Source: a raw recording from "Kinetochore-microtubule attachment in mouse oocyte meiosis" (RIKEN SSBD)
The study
The authors ask how the stability of kinetochore-microtubule attachments is regulated in space and time during meiosis I in mouse oocytes, including the roles of bivalent stretching, Aurora B/C kinase and kinetochore phosphorylation.

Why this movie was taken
It is one of several raw recordings of oocytes carrying an inner and an outer kinetochore marker, apparently to follow both through meiosis; this one is filed under the first 5 h of meiosis I. Left: confocal fluorescence, maximum projection of 17 planes 1.5 µm apart; green is listed as Hec1-mEGFP (outer kinetochore), magenta as tdTomato-CENP-C (inner kinetochore). Much green signal is filamentous; the record does not explain this, so the green label needs caution. Right: transmitted light, middle plane only. Field 27 µm, 0.060 µm per pixel. 15 frames about 19.5 min apart, 0 to 272.7 min; 7 are missing and black. The stage at time 0 is not recorded, no treatment is stated, and 'Nuf' is unexplained. Whole-field jumps are probably re-centring. Images are smoothed, with fixed contrast and bleaching uncorrected; projection hides depth, and events between frames are lost.

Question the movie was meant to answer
How do the positions and arrangement of the inner and outer kinetochore signals change, if at all, over these hours?

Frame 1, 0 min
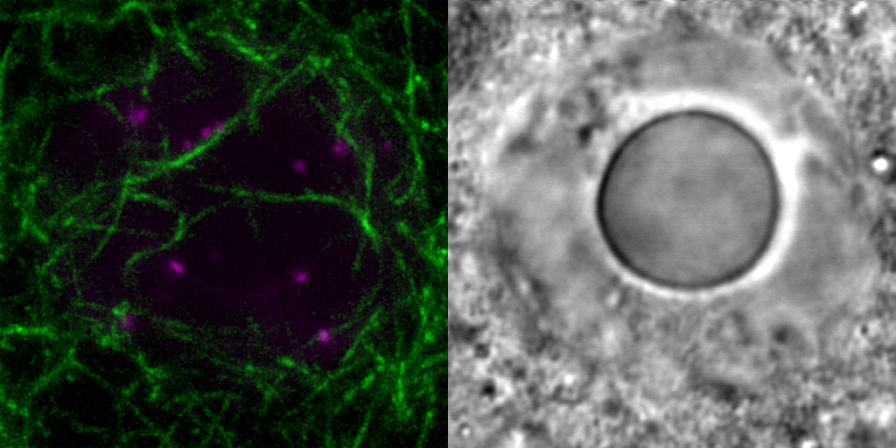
This is a mouse oocyte, probably still at the germinal vesicle stage just before or around entry into meiosis I. Its nucleolus is an intact, sharp-edged sphere about 11 µm across, sitting in smooth nucleoplasm surrounded by granular cytoplasm, though the nuclear boundary itself is not crisp enough to prove that the envelope is whole.

A mouse oocyte carries 20 bivalents, each a pair of homologous chromosomes held together by crossovers. Normally, once the envelope breaks down, microtubules build a spindle without centrioles, and outer-kinetochore Hec1, in the Ndc80 complex, binds them. Sister kinetochores act together so that homologues are pulled toward opposite poles; attachments start unstable and are stabilised over hours. The recording can test how CENP-C, marking the inner kinetochore, and Hec1 rearrange meanwhile.

For now CENP-C forms only about a dozen scattered foci in the nuclear region, some probably clustered centromeres, with no spindle-like order. Hec1-mEGFP shows no clear matching foci. Its signal instead follows a filamentous network, densest around the nucleus, that resembles cytoplasmic microtubules. Excess Hec1, perhaps with its partner Nuf2, could coat them, but that is a guess. Filaments crossing the nucleus may lie above or below it, since depth is projected.

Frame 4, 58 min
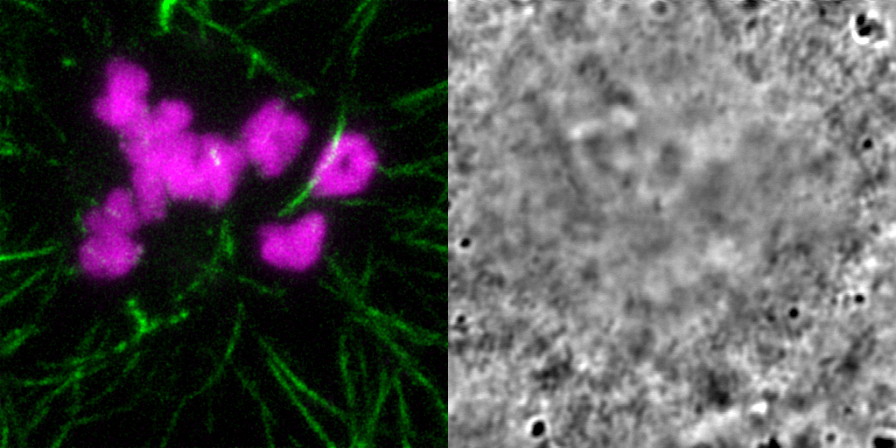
The oocyte has probably entered meiosis I between these frames. The nucleolus is gone from the imaged plane, the smooth nuclear area has given way to more granular contents, and microtubule-like filaments now reach between compact chromosome-sized bodies. The envelope has therefore probably broken down, as expected once CDK1 activity rises, though the moment itself was missed.

The tdTomato-CENP-C signal no longer picks out centromeres. It is far brighter and fills lobed bodies about 3-4 µm across, the size of condensed bivalents. One has a central gap, as in a ring bivalent with two crossovers. Excess CENP-C may now coat the chromatin, or this channel may carry another chromatin label; either way, inner kinetochores cannot be located.

Hec1-mEGFP makes a few tiny spots on these bodies, possibly kinetochores, but mostly follows straighter filaments pointing inward from the cytoplasm. A thick bundle passes one bivalent, although projection cannot prove attachment. The bivalents remain scattered, with no bipolar order; whether a spindle has begun cannot be told without a tubulin label.

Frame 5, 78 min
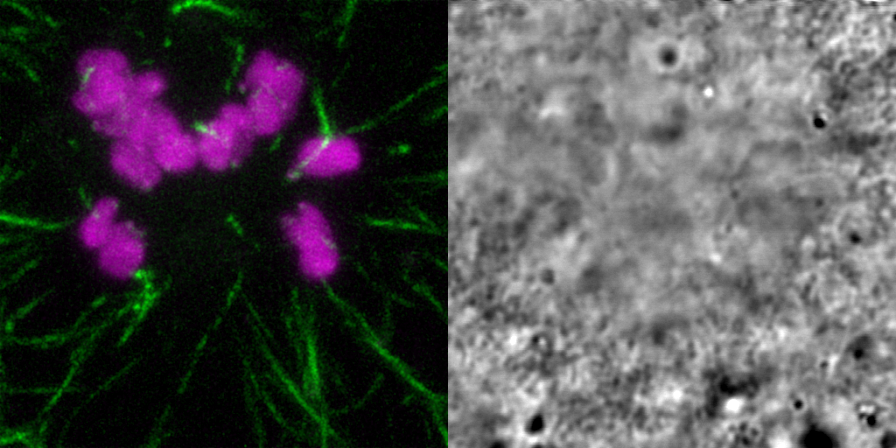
The bivalents are still being reorganised without bipolar order. The chromosome bodies have shifted by up to a few micrometres relative to one another and now form an open arc around a central space about 8 µm across. In other mouse oocytes, chromosomes move over the surface of a spherical spindle to form a belt (PMC12457643). Here only short filament pieces lie in the middle, with a faint Hec1-mEGFP haze that is stronger than between the filaments farther out. An unlabelled microtubule ball could therefore be opening the space; pulling from the periphery is another guess.

Hec1-mEGFP filaments still come mainly from the surrounding cytoplasm. The bundle beside the former ring-shaped bivalent now bends sharply at that body, and another thick bundle ends beside a lower one. Such persistent contact fits capture or lateral attachment, but overlap in depth could look the same. The ring's gap has closed from view, probably because the bivalent turned.

The tdTomato-CENP-C channel still fills whole bodies, slightly dimmer, perhaps from bleaching. Small CENP-C bumps are starting to show on them, and about half coincide with a Hec1-mEGFP spot, so the first kinetochores can be glimpsed. They are too few and faint to read stretching.

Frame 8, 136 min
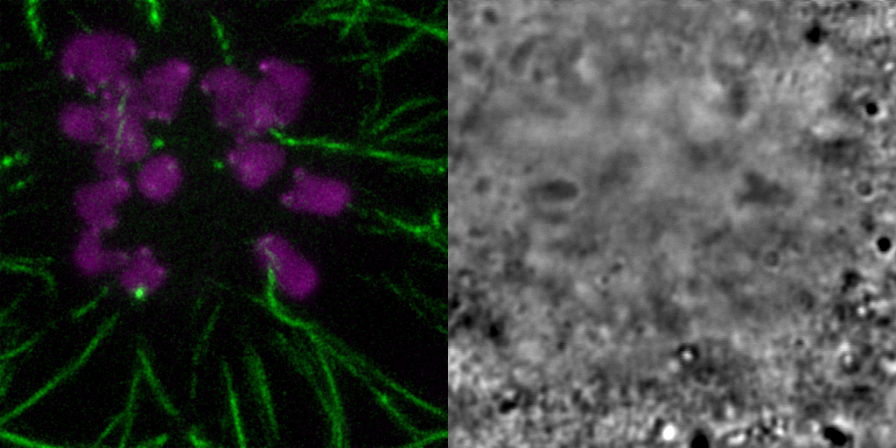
The bivalents have spread into a looser, more complete ring around a largely filament-free centre, still without bipolar order. They now look more individual, probably because neighbours separated or turned, although the route was lost in the missing frames.

Kinetochores can now be recognised: small CENP-C spots have emerged on many bivalents, often as pairs, and of 23 clear ones about 20 also carry a dim Hec1-mEGFP spot, far more than chance overlap gives. Hec1 has therefore joined CENP-C there, unlike at 0 min. On one side bivalent, two spots about 1.8 µm apart share the inward-facing end, while its body points outward, which fits a prometaphase belt formed over a spherical spindle (PMC12457643). An upper bivalent differs, with spots at its two ends about 3 µm apart, but its body is still broad, so this need not be stretching.

Hec1-mEGFP filaments remain mainly cytoplasmic. One bundle curves along a lower bivalent toward its spot-bearing tip, consistent with lateral attachment, though depth overlap remains possible. The body-wide tdTomato-CENP-C signal has dimmed markedly, helping reveal the spots; bleaching or loss from chromatin could explain this.

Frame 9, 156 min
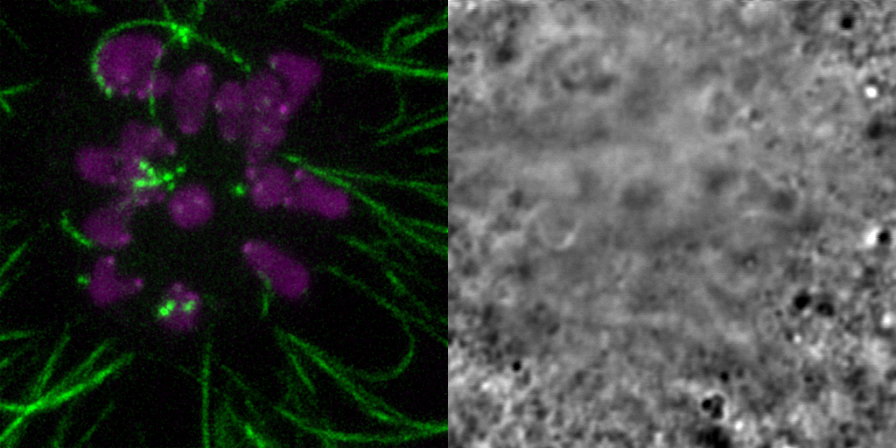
The bivalents remain in a prometaphase-like ring without bipolar order, but the ring has changed shape. It has narrowed in one direction by about a tenth while lengthening slightly in the other, with the lowest bivalent now about 2.4 µm closer to its neighbour across the ring. Active movement or a tilt of the ring in depth could do this.

Bright Hec1-mEGFP spots and short rods, about 3 µm across altogether, have gathered between bivalents at the inner edge of the ring, and the single spot on the lowest bivalent has become several. Most lack matching CENP-C foci and far outshine the dim Hec1 on kinetochores, so they are probably not simply kinetochores. Short microtubule bundles, microtubule-organising centres or Hec1 aggregates are possible, but whether they seed a spindle is unknown.

CENP-C foci are clearer, and nearly all those away from filaments carry Hec1, as kinetochores should. A V-shaped bivalent has one at each arm tip, about 2 µm apart, both facing inward, while an upper bivalent has them at opposite ends, about 3.7 µm apart. One filament now curves around an upper bivalent, while the bundle formerly traced toward a lower bivalent's inner tip now appears only along its outer flank, weakening the case for lasting attachment there.

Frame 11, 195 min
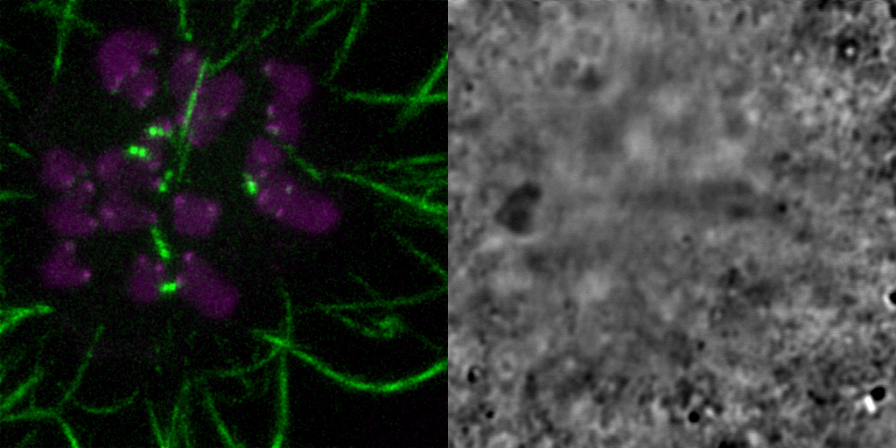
The bivalents are still rearranging in prometaphase without bipolar order. The ring has lost its even outline: the two lowest bivalents have come roughly 2.5 µm closer and now sit side by side, while the V-shaped one has kept about the same distance from the nearer of them. The ring is no narrower overall, so the earlier change of shape may have been tilt rather than steady gathering.

The Hec1-mEGFP cluster at the inner edge has given way to separate paired spots and short rods, most in a rough row about 9 µm long between bivalents. Several end beside a CENP-C focus, so some could be Hec1-coated stubs at kinetochores, although chance overlap is common in this crowded projection. Nearby, a straight filament about 7 µm long now enters the interior from above. Microtubules may be organising the row, but this is no recognisable spindle axis.

Most CENP-C foci again carry only a dim Hec1 spot, distinct from the bright bodies. The V-shaped bivalent's pair is still about 2 µm apart, and one lowest bivalent carries two at its inward end about 1.1 µm apart, so these two show no sign of stretching or biorientation. Most cytoplasmic filaments remain peripheral.

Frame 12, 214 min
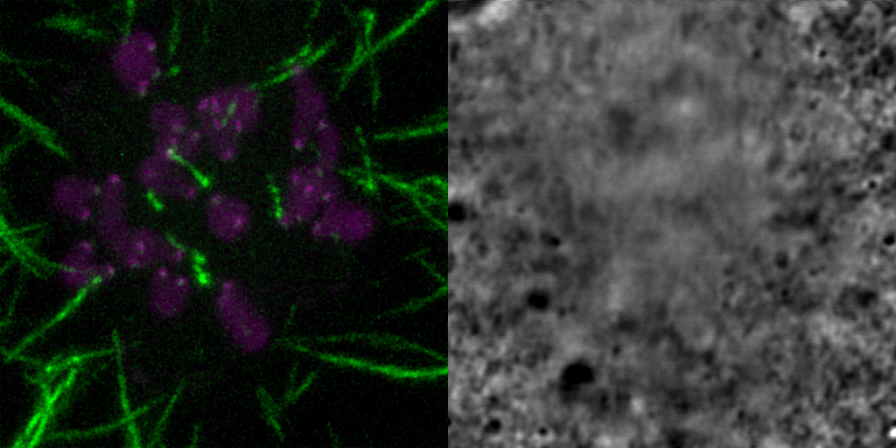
Some bivalents are now beginning to stretch, although most remain loosely scattered in prometaphase. At one side of the group a bivalent has become slender, with a CENP-C focus at each end about 4.6 µm apart; at 195 min what is probably the same bivalent had foci about 2.6 µm apart on a bent, broader body. A slender neighbour lies nearly parallel, its probable end foci about 2.8 µm apart. This fits homologous kinetochores being pulled in opposite directions, though turning into the image plane could add to the change. Both ends of the longest bivalent carry Hec1, and a cytoplasmic Hec1-mEGFP bundle crosses one of them.

Other bivalents lag. The V-shaped one's foci are still about 2 µm apart although a Hec1-mEGFP bundle now ends within about 1 µm of one of them, nearly 2 µm closer than before; this fits capture, but overlap in depth remains possible. A lower bivalent's inward-facing pair stays about 1.1 µm apart.

Hec1-mEGFP bodies inside the ring have changed from mostly compact pairs to more elongated, beaded rods up to about 3 µm long, several slanting the same way. Short microtubule bundles or joining Hec1 aggregates could explain this. The long interior filament is gone and the row is broken up, so neither was a stable spindle axis.

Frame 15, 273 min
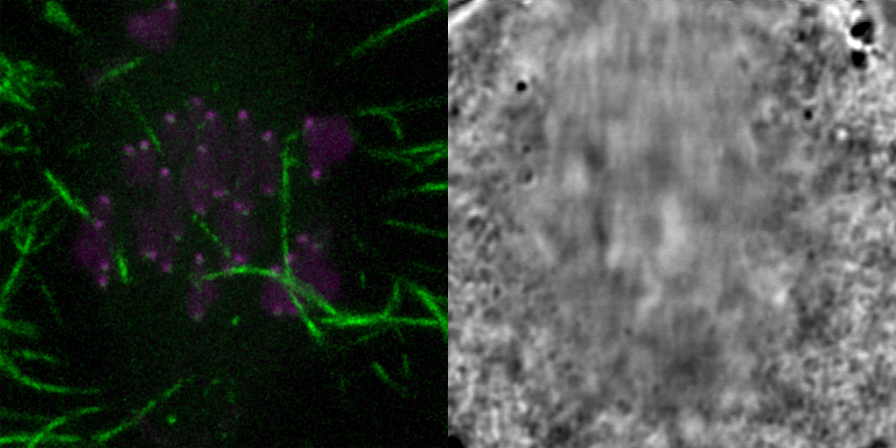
The oocyte has built a working bipolar arrangement: many bivalents now appear bioriented, with homologous kinetochores pulled toward opposite poles. Their bodies have become long, parallel and slender, and CENP-C foci cap opposite ends roughly 3-5.5 µm apart, although some pairings are ambiguous in projection. Stretching that was limited to a few bivalents at 214 min is now shared by most of the central group, which fits stabilising attachments pulling against crossovers that still hold homologues together. The spread was lost in the hour's gap.

All the clear CENP-C foci away from filaments carry a dim Hec1-mEGFP spot, so both kinetochore layers now sit at the stretched ends. Their separation is too close to the optical limit to read.

Alignment is incomplete. Compact bivalents remain at the edges and one lies well beyond the group; one side bivalent nevertheless has two foci about 3 µm apart along the common axis. In other mouse oocytes, chromosomes in the inner part of the spindle also stretch earlier than outer ones (PMC12457643).

The central cytoplasm is smooth and faintly streaked along that axis, probably the spindle, and holds a diffuse Hec1-mEGFP haze about twice as bright as outside. Filaments stay mostly outside it, so they are not the bulk of spindle microtubules; they may be a microtubule subset or Hec1-containing polymers. The beaded rods have largely gone, while one branched bundle crosses the lower flank without evident spindle order.

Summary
In meiosis I, a mouse oocyte must attach each bivalent's homologous kinetochores to opposite spindle poles while crossovers hold the homologues together. Pull against those crossovers stretches the bivalent.

At 0 min this oocyte still had an intact nucleolus and about a dozen scattered CENP-C foci, so it was probably at the germinal vesicle stage. By 58 min it had probably broken down its nuclear envelope: the nucleolus was gone from view and compact bivalents had appeared. The bivalents opened into an arc by 78 min and a looser ring by 136 min, with some paired kinetochores facing inward, as in a prometaphase belt. They shifted repeatedly to 195 min, while bright Hec1-mEGFP bodies appeared among them. By 214 min one or two bivalents at one side were slender and probably stretched. By 273 min many were slender, parallel and probably bioriented, within smooth, streaked cytoplasm that is probably the spindle. A few stayed compact at or beyond the edge, so alignment was unfinished. The spindle is not labelled, so when it became bipolar is unknown.

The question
The movie answers it largely for position, not for spacing. CENP-C foci are scattered at 0 min and mostly hidden by body-wide signal at 58 and 78 min. They are readable from 136 min, mostly as pairs 1-2 µm apart, with one bivalent whose foci sit at its two ends 3-4 µm apart at 136 and 156 min. One pair is 4.6 µm apart at 214 min, and at 273 min foci cap opposite ends of many bivalents, roughly 3-5.5 µm apart along a common axis. Some pairings are ambiguous in projection.

For the outer kinetochore, dim Hec1-mEGFP spots are present beneath the bright filaments. Hec1 is essentially absent from CENP-C foci at 0 min, coincides with about half at 78 min, and with about 85-100% of the clear ones from 136 min on. Other work likewise finds Hec1 outside the germinal vesicle and off kinetochores at that stage (PMC3659288). The two layers then move together to the stretched ends. Their spacing is too close to the optical limit, and attachment stability cannot be measured.

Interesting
1. Hec1-mEGFP filaments stay mostly outside the probable spindle, which instead holds a diffuse Hec1 haze. In three other oocytes of the set the filaments fade to about a tenth of their first coverage, while here they persist to 273 min, yet many bivalents still biorient. They could be Hec1-containing polymers, perhaps with Nuf2 if "Nuf" means that, or a subset of microtubules. The exclusion is fairly certain, the identity is not. Tubulin co-labelling, nocodazole and lower expression would test this.

2. Bright Hec1-mEGFP bodies gather between bivalents at 156 min, appear as pairs and rods at 195 min, elongate by 214 min and have largely gone by 273 min. Several end beside a CENP-C focus at 195 min, perhaps by chance. They might be short bundles at kinetochores, microtubule-organising centres or aggregates. Their appearance is certain, any role a guess. Pericentrin and tubulin labelling with imaging every 1-2 min would help.

3. Stretched and compact bivalents coexist at 214 and 273 min, and at 273 min the stretched ones are central. In other mouse oocytes inner chromosomes stretch before outer ones (PMC12457643), which fits, although the first stretched bivalent here lay at one side. The filaments might also hold some back. The coexistence is clear, the cause unknown. Tracking kinetochores in 3D, with cold-stable microtubule assays and oocytes lacking the filaments as controls, would distinguish these.

